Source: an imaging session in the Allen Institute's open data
# Somatostatin cells in four visual areas: bursts on a blank screen, and preferences that move with the eye

A mouse sits still in front of a blank grey screen and takes a few licks at a spout that offers no reward. In its primary visual cortex, the somatostatin (Sst) inhibitory neurons barely stir. Next door, in the anterolateral area, most of the Sst cells burst together, often more strongly than they do to a flashed picture.

Minutes later the mouse is watching one photograph flash over and over. Its eye jumps sideways, and on the next flash some Sst cells fall silent while others take over.

These are the two most striking things in this session. Sst cells are often treated as one broad source of inhibition. Here their activity depended on which area they sat in and on where the eye pointed.

## The circuit and the experiment

From other work, Sst cells are known to collect excitation from many surrounding pyramidal cells, through synapses that strengthen with repeated firing. They return inhibition mainly to those cells' dendrites. They also inhibit, and are inhibited by, VIP interneurons, which are active during arousal and running.

The recording comes from one five-month-old male mouse in the Allen Institute's Visual Behavior project. Its Sst cells carried the calcium indicator GCaMP6f and were imaged about 11 times a second. There were 24 cells in primary visual cortex (V1), 22 in the lateromedial area (LM), 22 in the anterolateral area (AL) and 3 in the anteromedial area (AM). The first three areas were each sampled at an upper depth near 175 µm and a lower one near 275 µm; AM only at the lower. Seven further apparent cells, probably optical ghosts of cells in a paired plane, are left out. Activity is given as the percentage rise in fluorescence over baseline (ΔF/F).

The session began with five minutes of grey screen. For the next hour, one of eight photographs flashed for a quarter of a second every three quarters of a second, and the mouse earned water by licking when the picture changed. About 4% of flashes were omitted. Five more minutes of grey and ten showings of a 30-second film followed.

The pictures were familiar from 18 earlier sessions. For the first 43 minutes the mouse caught 95 of 118 changes and licked on 3 of 16 sham changes, though it often licked too early. It then largely quit, catching 5 of 90.

Of the 71 cells, 67 rose with the flashes, a few only weakly. These "typical" cells reached half their peak about 0.12 s after picture onset, and none rose when a flash was omitted. That is the usual behaviour of Sst cells in this task (iScience 2025, PMC11787536).

## AL cells burst together when the resting mouse stirs

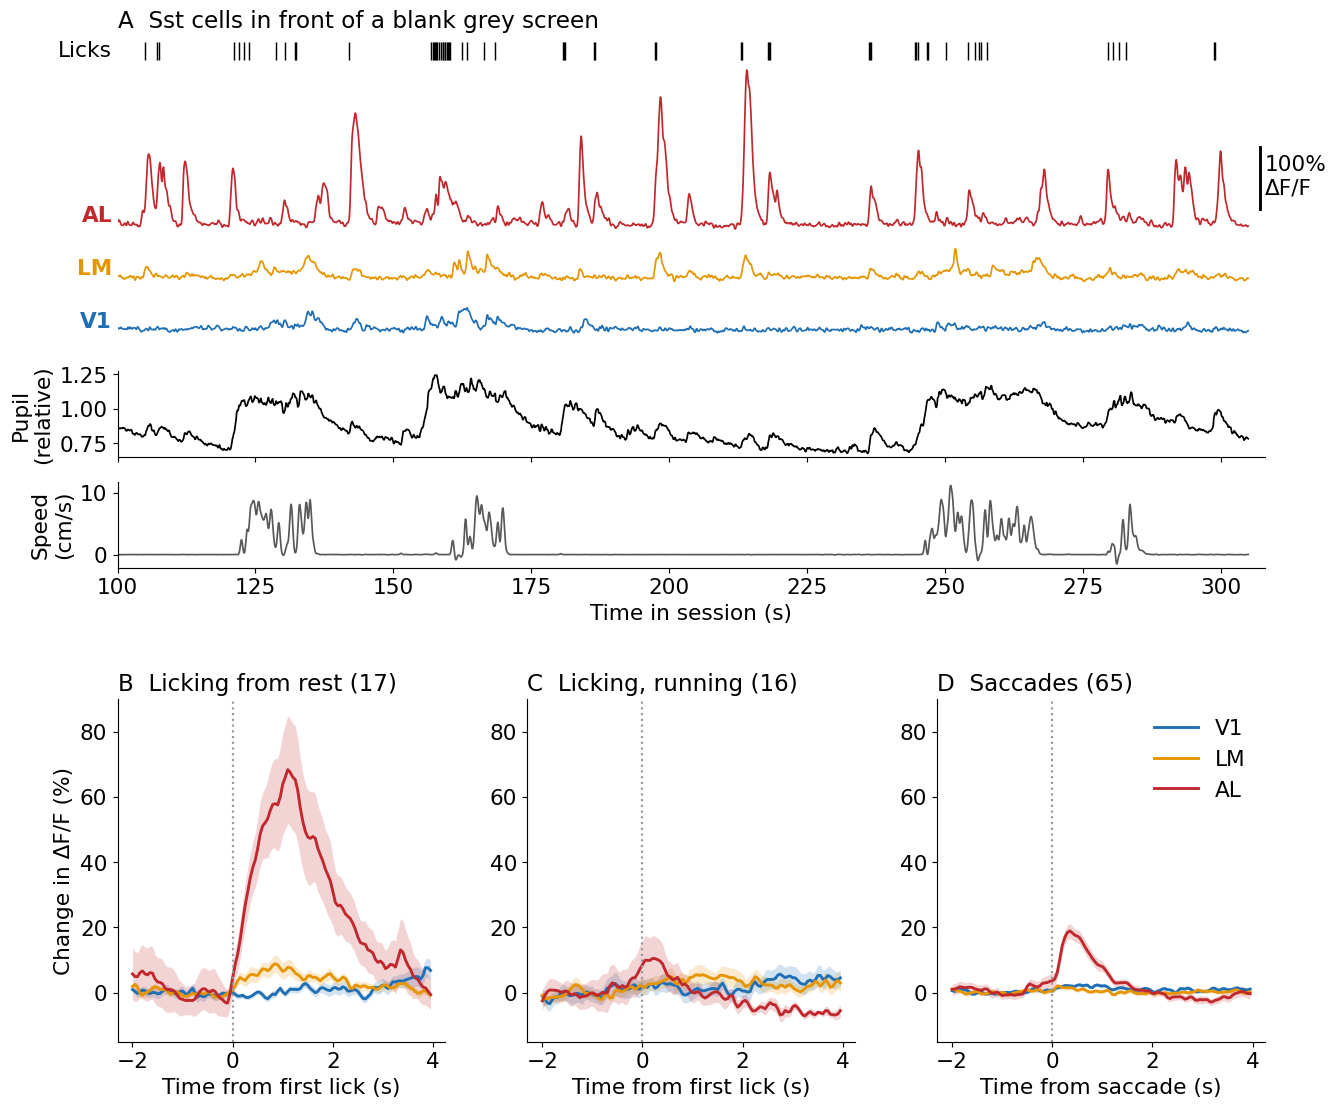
During the opening grey screen, the AL cells produced 27 shared bursts (panel A; each trace is an area's average). A typical burst lasted 1.3 s, recruited 13 of the 22 cells and lifted their average to about 95% ΔF/F. Pairs of AL cells had a median correlation of 0.56 in this period, against 0.07 in LM and 0.04 in V1.

Fifteen bursts began within half a second of a lick, where chance would give six. When the mouse started licking from rest, which happened 17 times, AL cells rose by 56% ΔF/F on average, LM cells by 7% and V1 cells by under 1% (panel B). Nineteen of the 22 AL cells took part. For comparison, an average picture flash raised the AL cells by 15%.

Licking alone is not enough. Licks made while the mouse was on the move raised AL by only 2% (panel C), and some large bursts came with no lick at all. The response to licking from rest also varied widely, with a median of 21%. It tended to be largest when the pupil had been smallest, and the pupil then widened by about 8%. What seems to matter is a brief stirring out of quiet.

The same regional difference returned an hour later with a different trigger. During the second grey screen the mouse ran most of the time and made 65 saccades, or quick eye jumps. After these, 17 of the 22 AL cells rose, and the area's average climbed by 15%, against 1–2% in V1 and LM (panel D). Two of the three AM cells joined in. Many saccades fell in brief pauses in running, but pauses without a saccade did nothing.

Movement of the brain is an unlikely explanation, since the tissue shifted no more in AL than in V1. AL cell bodies also brightened about six times more than the tissue around them.

Only the lick effect needed a blank screen. During the picture task, licking from rest added just 5% in AL, much like the 4% in V1. Saccades still added 15% in AL, against 7% in V1 and 4% in LM.

Other work shows that saccades send a non-visual signal to V1 through the pulvinar (Nature 2022, PMC9534749). In a large survey, Sst cells were the class that most often responded to saccades, at 22% (eNeuro 2023, PMC10506534). My guess is that a movement or arousal signal excites the local AL network, and its Sst cells respond by inhibiting dendrites for a second or so. A visual cause remains possible: these cells might see the mouse's own snout or whiskers, or the screen's edge.

## Eye position changes which picture a cell prefers

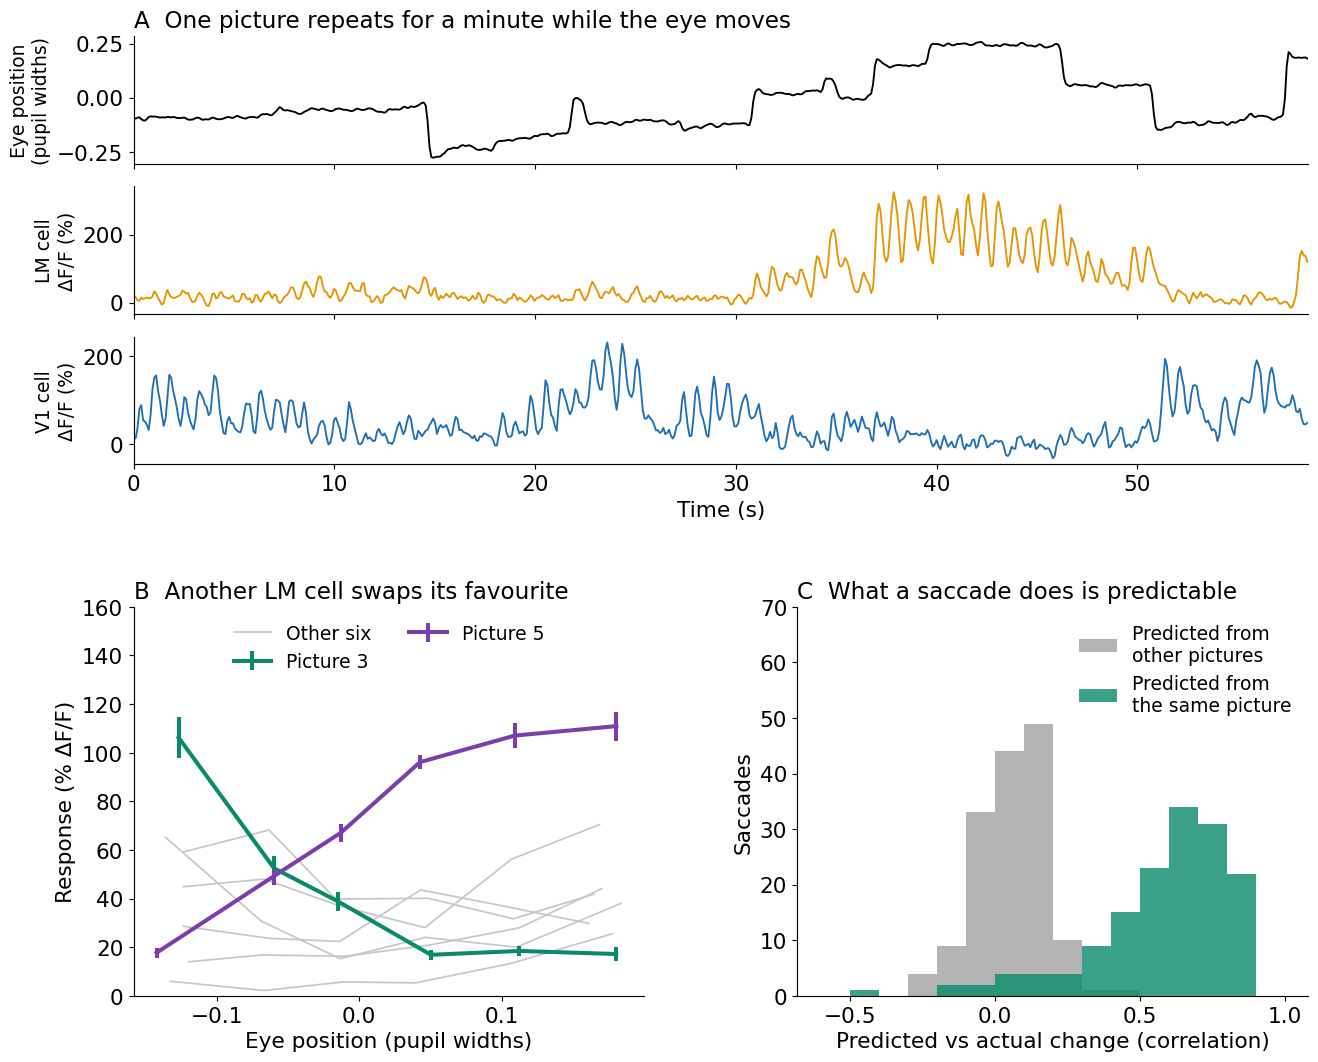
The mouse made 314 saccades during the task and held each new eye position for seconds. The outer quarters of its horizontal eye positions lay, on average, a quarter of a pupil's width apart. Such shifts could switch cells on and off while the picture stayed the same (panel A).

The population's mean response was similar at the two ends of the range, 21% and 19% ΔF/F, although V1's was about a third larger at one end. The main change was in what each cell preferred. One of the clearest, in LM, answered picture 3 about six times more strongly than picture 5 at one end, and reversed that ratio at the other (panel B).

Changes of preference were the rule. A cell's profile across the eight pictures repeated well between separate trials at the same eye position, with a median correlation of 0.87. Between opposite eye positions, that fell to 0.42. The favourite picture differed in 69% of cells across positions, against 34% from trial noise alone.

Eye position mattered at least as much as running, pupil size and licking together. Picture identity, recent flash history and time in the session predicted 17% of a typical cell's flash-to-flash variance on held-out trials. Adding the three behavioural measures gave 22%, adding eye position instead gave 24%, and adding both gave 30%. Eye position improved the prediction beyond chance in 63 of the 67 typical cells.

Single saccades make the clearest case. For 151 saccades made during an unchanging picture, the pattern of cells that rose and fell could be predicted from other showings of that picture, with a median correlation of 0.64 (panel C). Predictions borrowed from the other pictures reached 0.07. The new pattern was present on the first flash after the jump, and was about equally predictable in V1, LM and AL. In 27 cells, the same shift clearly strengthened the response to one picture and weakened it to another, which a change in focus or arousal would not readily do.

The probable mechanism is simple. Each cell is driven by a particular patch of retina, and a saccade slides a different part of the photograph onto it. Whatever pooling these cells do, they remain sensitive to position, even in the higher areas. Picture identity still survives in the group: the 71 cells identified the picture on 88% of held-out single flashes, where chance is one in eight.

## One picture leaves the V1 cells nearly silent

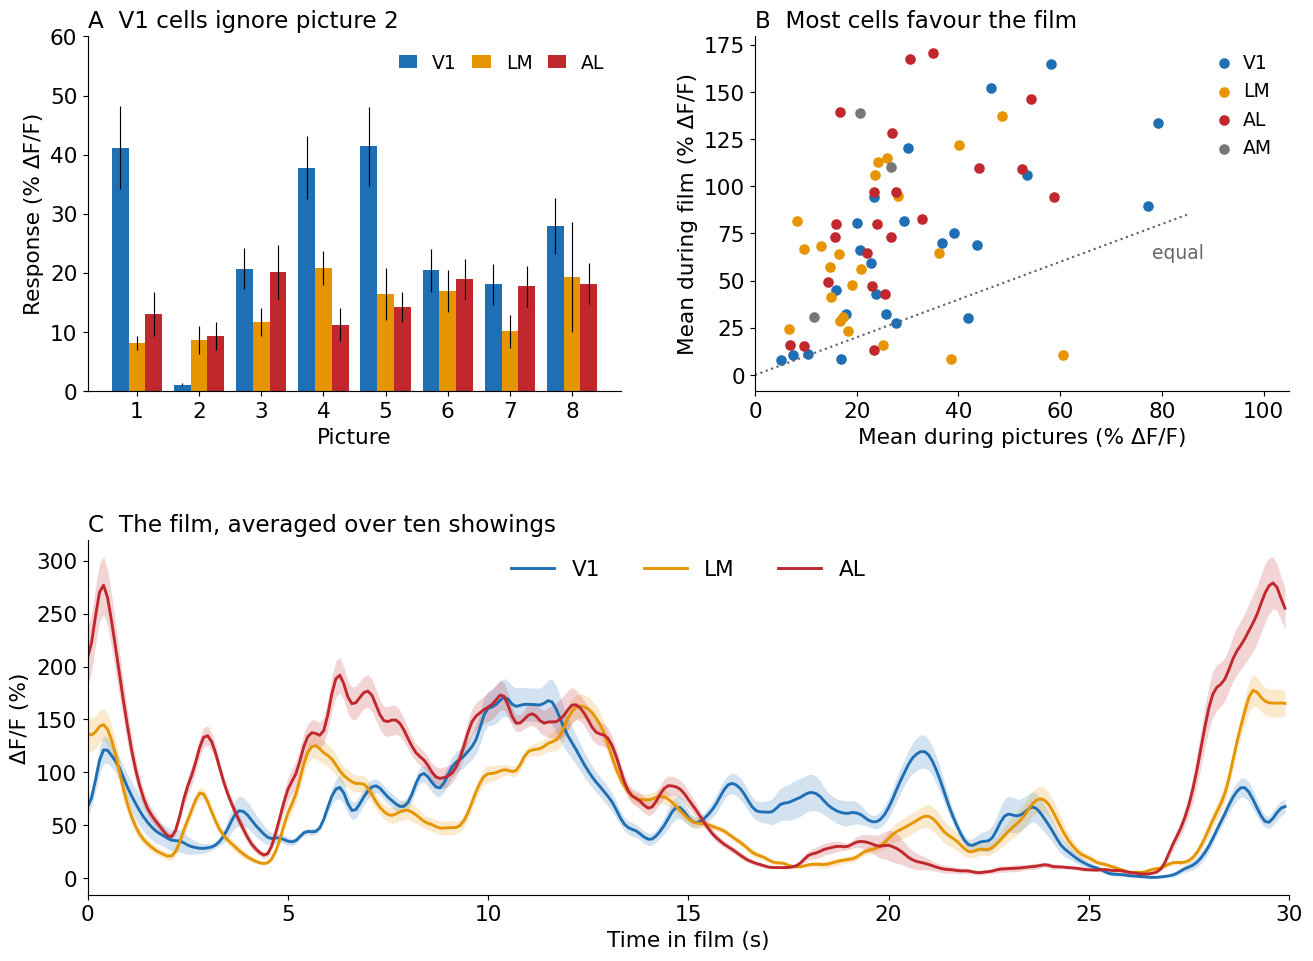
Picture 2, known as im036 in the Allen set, raised the 22 typical V1 cells by just 1% ΔF/F over its 503 flashes (panel A). The other seven pictures averaged 30%. No V1 cell exceeded 4%, at either depth. Neither eye position nor running rescued it: in the running mouse it gave 2%, against 45% for the rest. The LM and AL cells did respond, at about 9%.

So cells with different favourites shared one blind spot. The likeliest reason is that this patch of V1 looked at a nearly featureless part of that photograph. This is a guess, because neither the pictures nor receptive field maps were available. Whatever the cause, a flash alone does not recruit these cells.

The mouse was also worst at noticing changes to this picture, catching 8 of 15 while engaged, against 87 of 103 for the others. Across the eight pictures, hit rate followed the V1 response with a rank correlation of 0.90, but not the LM or AL response. This is only a hint. One of eight pictures would score that badly by chance about 6% of the time, and a faint picture could weaken both measures independently.

## The film drives the cells harder than the pictures, especially beyond V1

Sixty-four of the 71 cells were more active during the film than during the task, by a median factor of 2.7 (panel B). Film responses were very repeatable, with a median correlation of 0.94 between the averages of alternate showings. The advantage was absent from the grey period just before, so slow drift does not explain it. The mouse was more aroused during the film, but with a similarly wide pupil the factor was still about two.

Part of the advantage is expected, since the pictures were on screen only a third of the time and calcium accumulates under steady drive. The areas differed, however. A cell's best moment in the film exceeded its best picture by a median factor of 2.2 in V1, 4.2 in LM and 5.9 in AL. This partly reflects V1's stronger picture responses: averaged over the film, V1 and LM were about equally active. In V1, it was mainly the lower cells that gained little from the film.

The areas also favoured different passages (panel C). AL cells averaged 123% ΔF/F over the first half of the film, then dropped to 16% between seconds 17 and 25. V1 cells fell only from 82% to 63%. LM followed AL more closely than it followed V1, with correlations of 0.85 and 0.53.

Excitatory cells in anterior visual areas are known to favour fast-changing stimuli (Nature Communications 2022, PMC9170684). AL's Sst cells may inherit a taste for motion from their neighbours. The areas may also have viewed different parts of the screen, and the film differed from the pictures in familiarity as well as motion.

## Running doubles the response to pictures, but not to the film

With the same pictures on screen, the typical cells' flash response was twice as large during running as at rest, 37% against 19% ΔF/F. Sixty-three of the 67 cells increased with running, and the gain was similar in V1, LM and AL. It held early and late in the task, and away from licks and saccades.

Arousal accounts for part of this. In the resting mouse, responses grew from 15% to 22% between the smallest and largest thirds of pupil size. When the pupil was already wide, running added a factor of only 1.4.

Quitting the task had no detectable effect of its own. Responses fell by about a quarter after the mouse gave up, but it also ran less. At rest and at similar pupil size, they were about 19% both before and after.

On the second grey screen, running did almost nothing to these cells: 11% against 10%. That departs from other work in V1, where running raised Sst activity even on a grey screen and failed to do so only in darkness (eLife 2016, PMC5030095; Neuron 2018, PMC5946730). The film was a second surprise. At matched moments, activity during running was 0.96 times that at rest, although the mouse ran about three times faster than in the task.

My guess is that running amplifies the visual excitation reaching these cells, and that this blank screen supplied too little to amplify. During the film the amplification may already have been near its limit. The resting pupil was then almost as wide as the running pupil had been in the task, though screen brightness also affects it. Saturation of the cells or the indicator could contribute.

## Lower cells are slower to take up a new picture

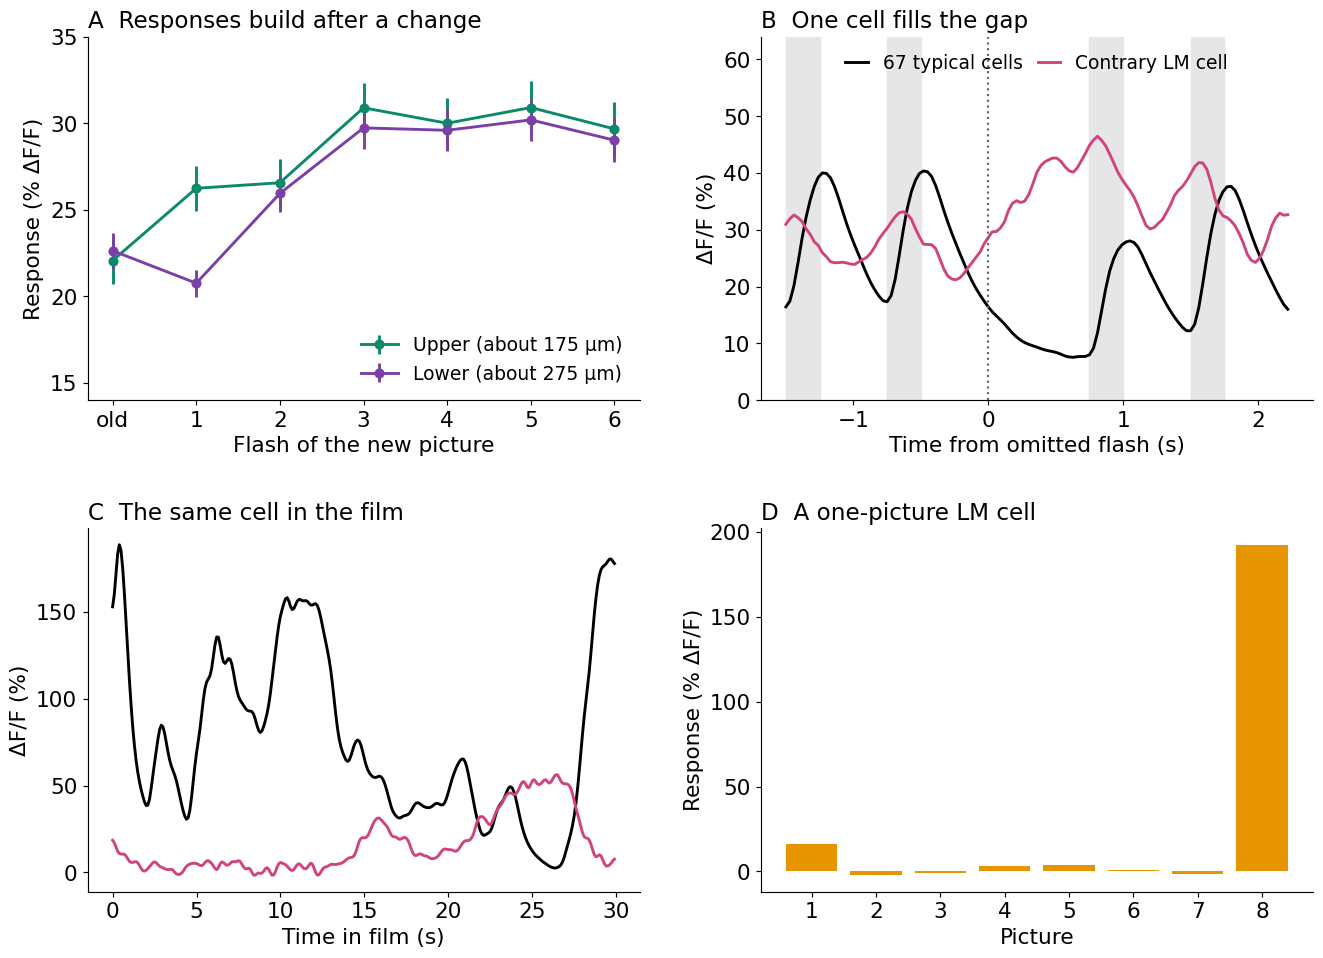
A new picture did not draw its largest response on its first flash. Allowing for calcium left over from earlier flashes, responses grew until about the third (panel A). In the lower cells, the first flash gave 70% of the response to flashes three to five. In the upper cells it gave 86%. The depth difference had the same direction in V1, LM and AL.

The first flash was reliably weaker in 22 of 29 lower cells and 13 of 38 upper cells, and reliably stronger in only four cells overall. Compared with the last flash of the old picture, the upper cells stepped up by about a fifth, while the lower cells dipped slightly.

Drinking exaggerates the build-up but is not needed for it. On changes that the mouse ignored after quitting, the figures were 77% for lower cells and 86% for upper cells. The flash after an omission also gave a response about 23% smaller, a drop seen only once leftover calcium is allowed for. The next was back to normal.

Strengthening synapses onto Sst cells could produce this, as could a brief bout of inhibition from VIP cells, which are known to ramp up during omissions. If calcium tracks output, the lower cells inhibit dendrites from the first flash but need about 1.5 s to reach full strength. That could give new input a head start.

## A few cells break the rules

Four cells were more active in the gaps between pictures than during them. Two were in V1 and two in LM, all at the lower depth.

One of these LM cells behaved much like a VIP cell. It was the only one of the 71 to rise during omissions, by 15% ΔF/F (panel B). It followed running speed on both grey screens, with correlations of 0.75 and 0.63. The film suppressed it: during running it fell from about 100% on grey to 22%. It recovered when the other Sst cells went quiet, giving a correlation of −0.62 with their average (panel C). Its omission response may therefore be simple release from inhibition, with no expectation involved.

The other three followed running on the opening grey screen but not on the closing one, when the mouse ran much harder. Nothing measured here explains that loss.

A fifth cell, in upper LM, was a specialist (panel D). It rose by 193% to picture 8 and by no more than 16% to any other. It gave a large response on 93% of that picture's flashes and 1% of the rest, and it all but ignored the film. A typical cell, by contrast, answered three of the eight pictures with at least half its best response.

These exceptions could be rare Sst subtypes or cells of another class. This mouse line is known to label some fast-spiking interneurons, 6–10% of labelled cells in most cortical layers but only 2–3% in layers 2/3 of V1 (Frontiers in Neural Circuits 2013, PMC3857604). Activity alone cannot settle their identity.

## What this adds up to

In this mouse, Sst activity depended on the picture and on where it fell on the retina. Picture responses grew with arousal and took a few flashes to build. In AL, the same class of cell also followed the animal's own small movements, bursting as a group when it stirred before an empty screen and rising after saccades with or without pictures.

Each area was sampled at one site in one animal, so a difference between areas could be a difference between patches of the visual field. No pyramidal or VIP cells were deliberately recorded, and the effects of this inhibition on its targets remain inferred.

